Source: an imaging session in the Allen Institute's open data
# A still image keeps a running mouse's visual cortex busy, and the active cells keep changing

A mouse running in front of motionless stripes ought to give its visual cortex little to do. In this session, the cortex held on to the image. Each striped pattern switched on its own group of several hundred neurons, and the group stayed on for as long as the pattern did, in one case for 46 seconds. In rare pauses from running, the response fell below half.

The group's membership was much less steady. Within a few seconds, cells that answered the onset handed over to cells that had barely answered it. Over longer times, the responses to vertical stripes wandered along a ring of activity patterns, in jumps and slow glides that look like a record of eye movements. The mouse abandoned her task after 13 minutes, and between the working and idle periods many neurons appeared to change which pattern they preferred. Most of that change was a turn around the same ring. The likely explanation is that the neurons kept their tuning and the image moved on the retina.

## The circuit and the experiment

Primary visual cortex (V1) receives the eye's signals through the thalamus. They arrive most densely in layer 4 and pass up to layers 2 and 3. Many V1 neurons prefer edges of one orientation. "Simple" cells also care where the light and dark stripes fall, a property called spatial phase. "Complex" cells respond wherever the stripes fall.

The recording covers 4,081 neurons in a column of V1 400 µm wide, in one adult female mouse. Eight planes, from 49 to 321 µm deep, were imaged about 9.5 times a second. By depth, they run from the lower edge of layer 1 to about layer 4. Excitatory and inhibitory neurons alike carried the calcium indicator jGCaMP8s, tethered to ribosomes to concentrate it in cell bodies. Activity is given as the percentage rise in fluorescence over baseline (ΔF/F).

The mouse was at an early stage of training to detect visual changes. A stationary grating stayed on the screen for a median of 8 seconds, then switched between vertical and horizontal with no gap. A lick within a second earned water. Each orientation came in two versions, rotated 180° from each other. I call these twins A and B, and infer that they have their light and dark stripes exchanged. The hour of gratings held 365 changes, the first five with free water. Five minutes of grey screen came before and after it, and ten repeats of a 30-second film closed the session.

The mouse ran for 92% of the session, typically at 50 cm/s. For 13 minutes she was almost perfect, catching 78 of 79 changes and withholding licks on all eight completed sham trials, in which nothing changed. Then, having earned 0.57 ml, she quit and caught only 3 of the remaining 281. After five unsettled minutes she resumed steady running. Tuning and time courses below come from this long late period unless stated otherwise.

## 1. Two orientations recruit four separate groups of cells

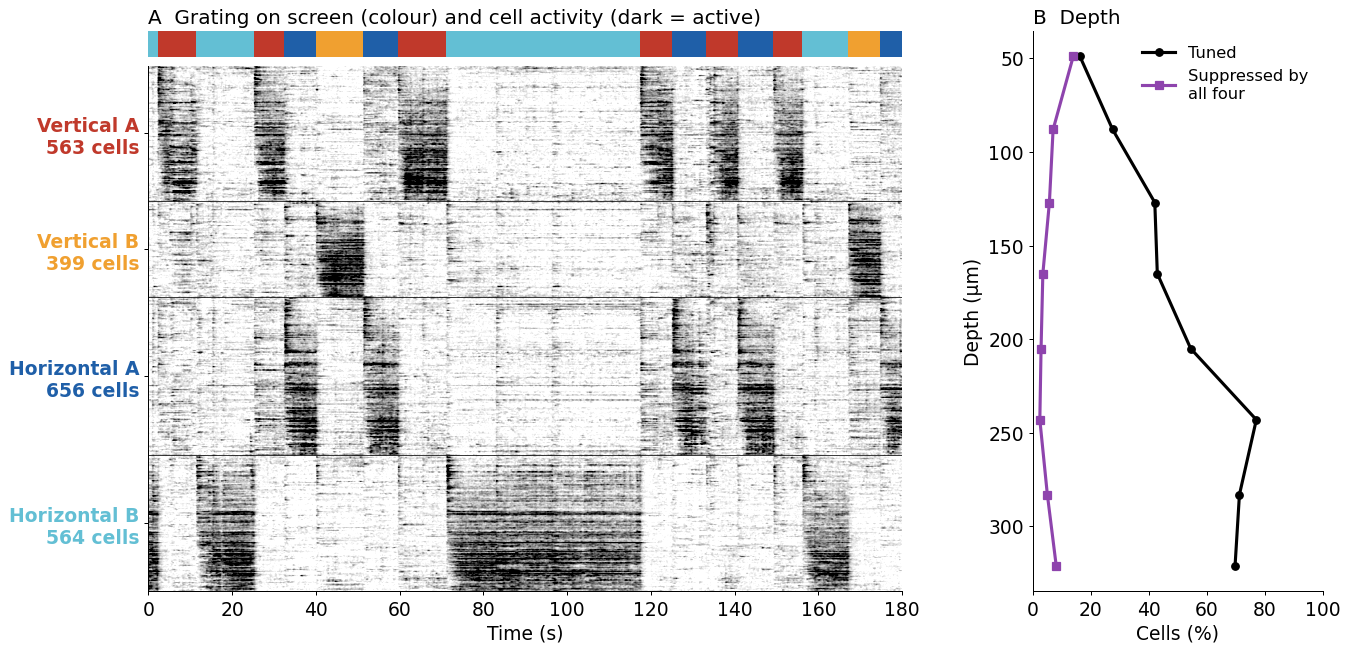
Just over half of the neurons (2,182, or 53%) were clearly tuned, with reliable differences of at least 10% ΔF/F between gratings. They formed four groups, one for each grating (panel A). On trials not used to choose them, tuned cells held 32% ΔF/F a few seconds into their preferred grating. They held only 4% for its twin, no more than the 5% for the perpendicular gratings. Only 11% of the cells with a lasting response answered the twin at least half as well.

Across the population, sustained responses to the same grating correlated at 0.95–0.98 between separate sets of trials. Responses to twins correlated at between −0.09 and 0.08. To this circuit, two vertical gratings were as different as a vertical and a horizontal one. That is the behaviour expected of simple cells, whose separate light-preferring and dark-preferring zones are excited by one arrangement of stripes and opposed by its reverse. The separation was less complete in the first third of a second, when the vertical twins correlated at about 0.5 (horizontal, 0.2).

The tuned fraction rose steeply with depth, from 16% at 49 µm and 28% at 88 µm to 70–77% at 243–321 µm (panel B). Measurement noise was similar across planes. O'Herron and colleagues (2020) likewise found that responsiveness nearly doubles from upper layer 2 to layer 4. Stronger direct thalamic drive is the probable reason.

The four groups were almost perfectly intermingled. Neighbours 15–50 µm apart shared a preferred grating in 26.2% of pairs, against 25.5% with positions shuffled. Shared moment-to-moment fluctuations were also weak, falling from a correlation of about 0.025 between neighbours to 0.009 beyond 300 µm. Weak clustering of tuning is known in mouse V1 (Ringach and colleagues, 2016), but here a cell's position said almost nothing about its preference.

## 2. Fading cells hand the image to slowly building cells

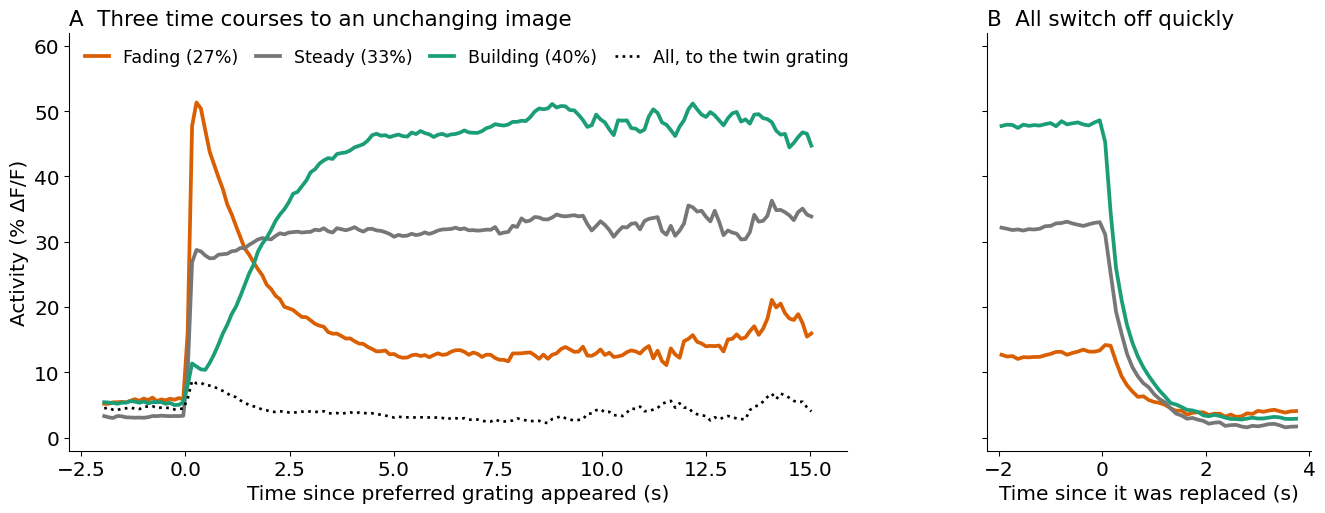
The average calcium signal of tuned cells did not decline. It stood at 26% ΔF/F just after onset, 32% at 4–7 seconds and 34% at 10–15 seconds. Over the single 46-second presentation, the responding group slipped only from 30% to 27%. Calcium smooths over brief bursts, and estimated firing did show an onset peak about four times the later, steady level.

This plateau went with running. Once the mouse had stood still for a second (45 pauses), the responding group held 14% ΔF/F, against 34% on the run.

The flat average hid opposite behaviours. In 27% of tuned cells the response faded to less than half, on average from 47% to 13% ΔF/F. In 33% it stayed roughly steady. In 40% it more than doubled, climbing on average from 11% to 46%. Counting also the cells tuned only briefly, fading and building cells were equally common (36% and 37%). These are divisions of a continuum, but a cell's place on it was dependable: 84% fell in the same class on independent trials. Fading cells were commoner at 88–165 µm (35%) than at 205–283 µm (23%).

Building cells took 1.6 seconds to get halfway up. The indicator's lag exaggerates the climb, but about two thirds of them still doubled after allowing for it. The same cells fell halfway within 0.4 seconds of the grating's removal and rose quickly during the film. The climb persisted during steadily fast running and without background correction.

Heintz and colleagues (2022) described a similar balance of depressing and sensitizing cells under drifting gratings. They traced it to different inhibitory inputs, from parvalbumin and somatostatin interneurons respectively. My guess is that building cells are held down by inhibition recruited at the onset and are released as it weakens. Whatever the cause, the mix of active cells carries information about how recently the scene changed.

## 3. The response to vertical stripes travels around a ring

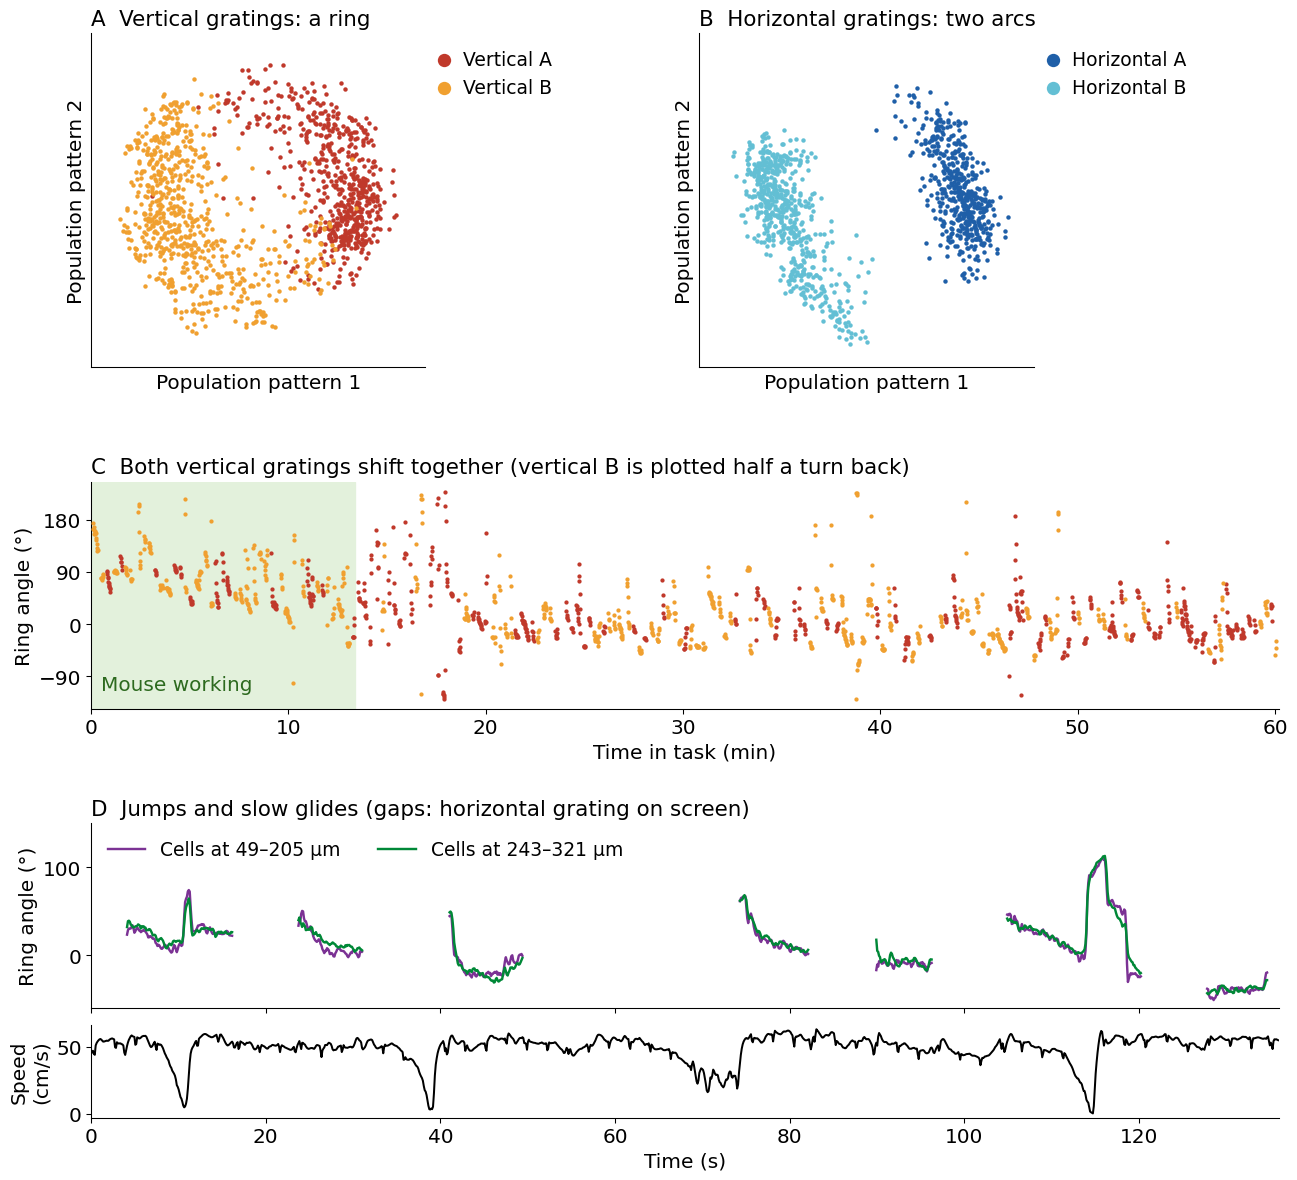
A fixed grating did not give a fixed pattern of activity, even after the onset had passed. Each dot in panels A and B is one second of running, placed by the two strongest patterns of variation across all cells. Over the whole hour, the two vertical gratings together trace a hollow ring, each covering about half, with the twins on average 177° apart. The horizontal gratings occupy two shorter arcs that never meet. Angles here describe position on the ring, not degrees of visual field.

The whole column moved around the ring together. Upper and lower planes, taken separately, agreed on the angle to a median of 5°, against 51° when their records were offset in time (panel D). The angle also mattered a great deal to single cells. Read from four planes, it predicted 36% of the second-to-second variance of vertical-preferring cells in the other four, over the hour. Knowing which vertical grating was actually on the screen predicted 17%. Adding running speed and task engagement to that raised it only to 24%.

The movement had two forms. During steady running, the angle tended to glide at 1–2° per second, in the same direction for both twins. It also jumped, by more than 45° within 0.4 seconds. In the late period there were 59 such jumps in 18 minutes of vertical stripes, and only 7 in 17 minutes of horizontal stripes. Of the vertical jumps, 78% came within a second of a marked slowing or stop, although such moments filled only 22% of the time. Stops typically displaced the angle by about 45°, relaxing over several seconds.

Eye movement is the simplest explanation. Sliding a grating across simple cells passes activity from one phase preference to the next, and a slide of one full cycle returns it to the start, making a ring. A sideways movement changes the phase of vertical stripes while largely sparing horizontal ones. Head-fixed mice are known to make rapid, mainly horizontal eye movements when they try to move their heads (Meyer and colleagues, 2020). This remains an inference: no eye record was available to me, and the angle carried over only loosely from one vertical presentation to the next (correlation 0.2, or 0.4 if she kept running). If it is right, much of what looks like noise in these neurons is an accurate report of the retinal image.

Movement around the ring does not account for the building cells. They climbed from 16% to 51% ΔF/F in ten presentations that began and ended at nearly the same angle, and they were common among horizontal-preferring cells too.

## 4. An apparent change of tuning is mostly a turn of the ring

The working and idle periods seemed at first to use different codes. Of cells that preferred a vertical grating late in the session, only 46% had preferred the same one while the mouse worked, and 32% had preferred its twin. Between two sets of late trials, 88% kept their preference and 4% swapped. Horizontal-preferring cells changed less, with 18% swapping between periods.

Both vertical patterns had turned the same way around the ring, by about 70° (panel C above). The horizontal patterns had moved about 50° along their arcs. Allowing for the turn removed most of the difference. Single seconds of response to the same vertical grating correlated at 0.11 between periods, against 0.22 within the late period. For moments at the same ring angle, judged from other cells, the values were 0.28 and 0.30. Even opposite twins resembled each other when their angles matched (0.18).

Orientation survived the turn intact. A readout based on late activity named the orientation of all 84 gratings from the working period. It told the horizontal twins apart in 42 of 42 cases, but the vertical twins in only 29 of 42.

The focal plane drifted by less than 1 µm, and the working mouse's frequent stops accounted for only about a fifth of the turn. Nor was it a switch thrown at the moment of quitting. The offset had already shrunk from about 95° in the first five minutes of work to about 50° in the last five. My best guess is a gradual change in resting gaze, both sideways and vertical, accompanying posture or arousal. Behaviour is known to contribute to apparent drift in visual codes (Sadeh and Clopath, 2022). This session suggests one concrete route by which it can imitate plasticity.

## 5. V1 keeps announcing changes that the running mouse ignores

Population activity began to rise within about 50 ms of a change and peaked a little after 100 ms. While working, the mouse was braking by 150 ms and licked at a median of 450 ms.

After she quit, the burst was only modestly smaller, 5.3% ΔF/F against 6.3%. At similar running speeds the gap narrowed to 5.7% against 6.3% and was no longer statistically clear. During running, the burst on a single ignored change exceeded activity on a sham trial in 97% of comparisons. The first 350 ms identified which of the four gratings had appeared on 96% of trials in both periods.

Running mattered far more than engagement. On the 27 ignored changes that found her standing still, the burst averaged only 0.8% ΔF/F, against 5.5% on the run. The new orientation was still readable on all 27.

The collapse from 99% to 1% success therefore did not come from a loss of visual evidence in these layers. The early burst is probably driven by thalamic input and amplified by running, with the decision to act made elsewhere. Satiety is a plausible reason for quitting, but it was not tested.

## 6. Activity halves for a second after a rewarded change

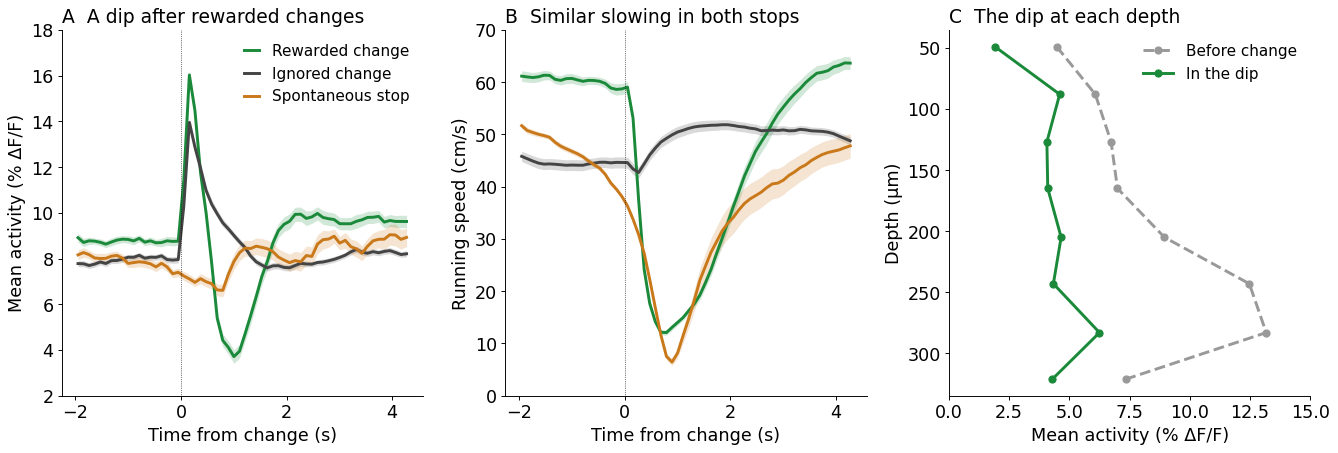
The large difference between working and idling came after the burst. Between 0.6 and 1.2 seconds after a caught change, mean activity fell to about half its earlier level, from 8.8% to 4.5% ΔF/F, although a fresh grating was on the screen. A fall occurred on 75 of 78 trials, was deepest at one second and was over by about 1.8 seconds. After ignored changes, activity in the same window was slightly raised.

Relative to ignored changes, 35% of neurons were reliably lowered and 8% raised. Activity fell by two thirds at 243 µm and only a quarter at 88 µm, but by more than half in the shallowest plane. Orientation could still be read out during the dip on 77 of 78 trials.

Running is known to boost V1, so braking to drink is the obvious explanation. Brief slowing alone was not enough. In 65 spontaneous, more gradual stops to a similarly low speed, activity slipped only from 8.1% to 7.5%. Twelve unrewarded changes that coincided with braking produced no dip on average, and 35 mostly short bouts of unrewarded licking produced little. Standing still for more than a second came much closer. It lowered activity from 8.4% to 5.8%, again most at 243 µm, and its effects on individual cells partly resembled the dip (correlation 0.44). The least active cells barely dimmed in the dip, which argues against a simple shift of focus.

Estimated firing began falling at about 0.3 seconds, before the first lick released the water, so water cannot be the only trigger. My guess is that the abrupt, practised stop quickly withdraws the thalamic or neuromodulatory drive that accompanies running. Narrowing of the eyelids cannot be excluded, and three late rewards brought no clear dip.

## 7. Gratings suppress about as many cells as they excite, and few cells ignore everything

During running, each grating held 19–23% of neurons above their level on the closing grey screen and 20–28% below it, counting reliable shifts of at least 5% ΔF/F. Against the opening grey screen the balance tipped the other way, with 20–28% raised and 18–20% lowered. Mean activity rose by only 1–3% ΔF/F. A lasting image mostly redistributed activity, as expected if the driven cells recruit inhibition onto the others.

A set of 206 neurons (5%) was suppressed by all four gratings. Their median activity was 21% ΔF/F on grey, 3% on gratings and 7% during the film. This was not fatigue from an hour of stimulation, because 87% of them also dropped between the opening grey screen and the first period of gratings. They were commonest in the shallowest plane (14%), rarest at 243 µm (2%) and more frequent again at 321 µm (8%). Some may be VIP interneurons, which are active during running and suppressed by high contrast. Layer 2/3 also contains pyramidal cells that prefer low contrast (Millman and colleagues, 2020), and this recording cannot tell the two apart.

Truly indifferent cells were rare. A quarter of the neurons were only weakly affected by the gratings, yet 90% of those followed the film repeatably, as did 96% of all cells. Only about 1% showed no detectable response to either, and four fifths of those lay in the top two planes. Detectable does not mean strong: about 10% of all cells were weakly modulated by both. Neurons that never fired may also have escaped detection. Still, most cells that looked idle during the task had simply not been shown something that suited them.

## What this suggests

In this one mouse, the upper layers of V1 held a lasting, phase-specific description of a still image, whether or not she used it. Its strength depended on running. Which cells carried it depended on how long the image had been there and, probably, on where the eye was pointing. Any circuit that learns this task from V1 therefore faces a shifting set of active neurons. Orientation, pooled over cells of all phases, stayed dependable throughout, and so did the brief burst at each change as long as she ran.

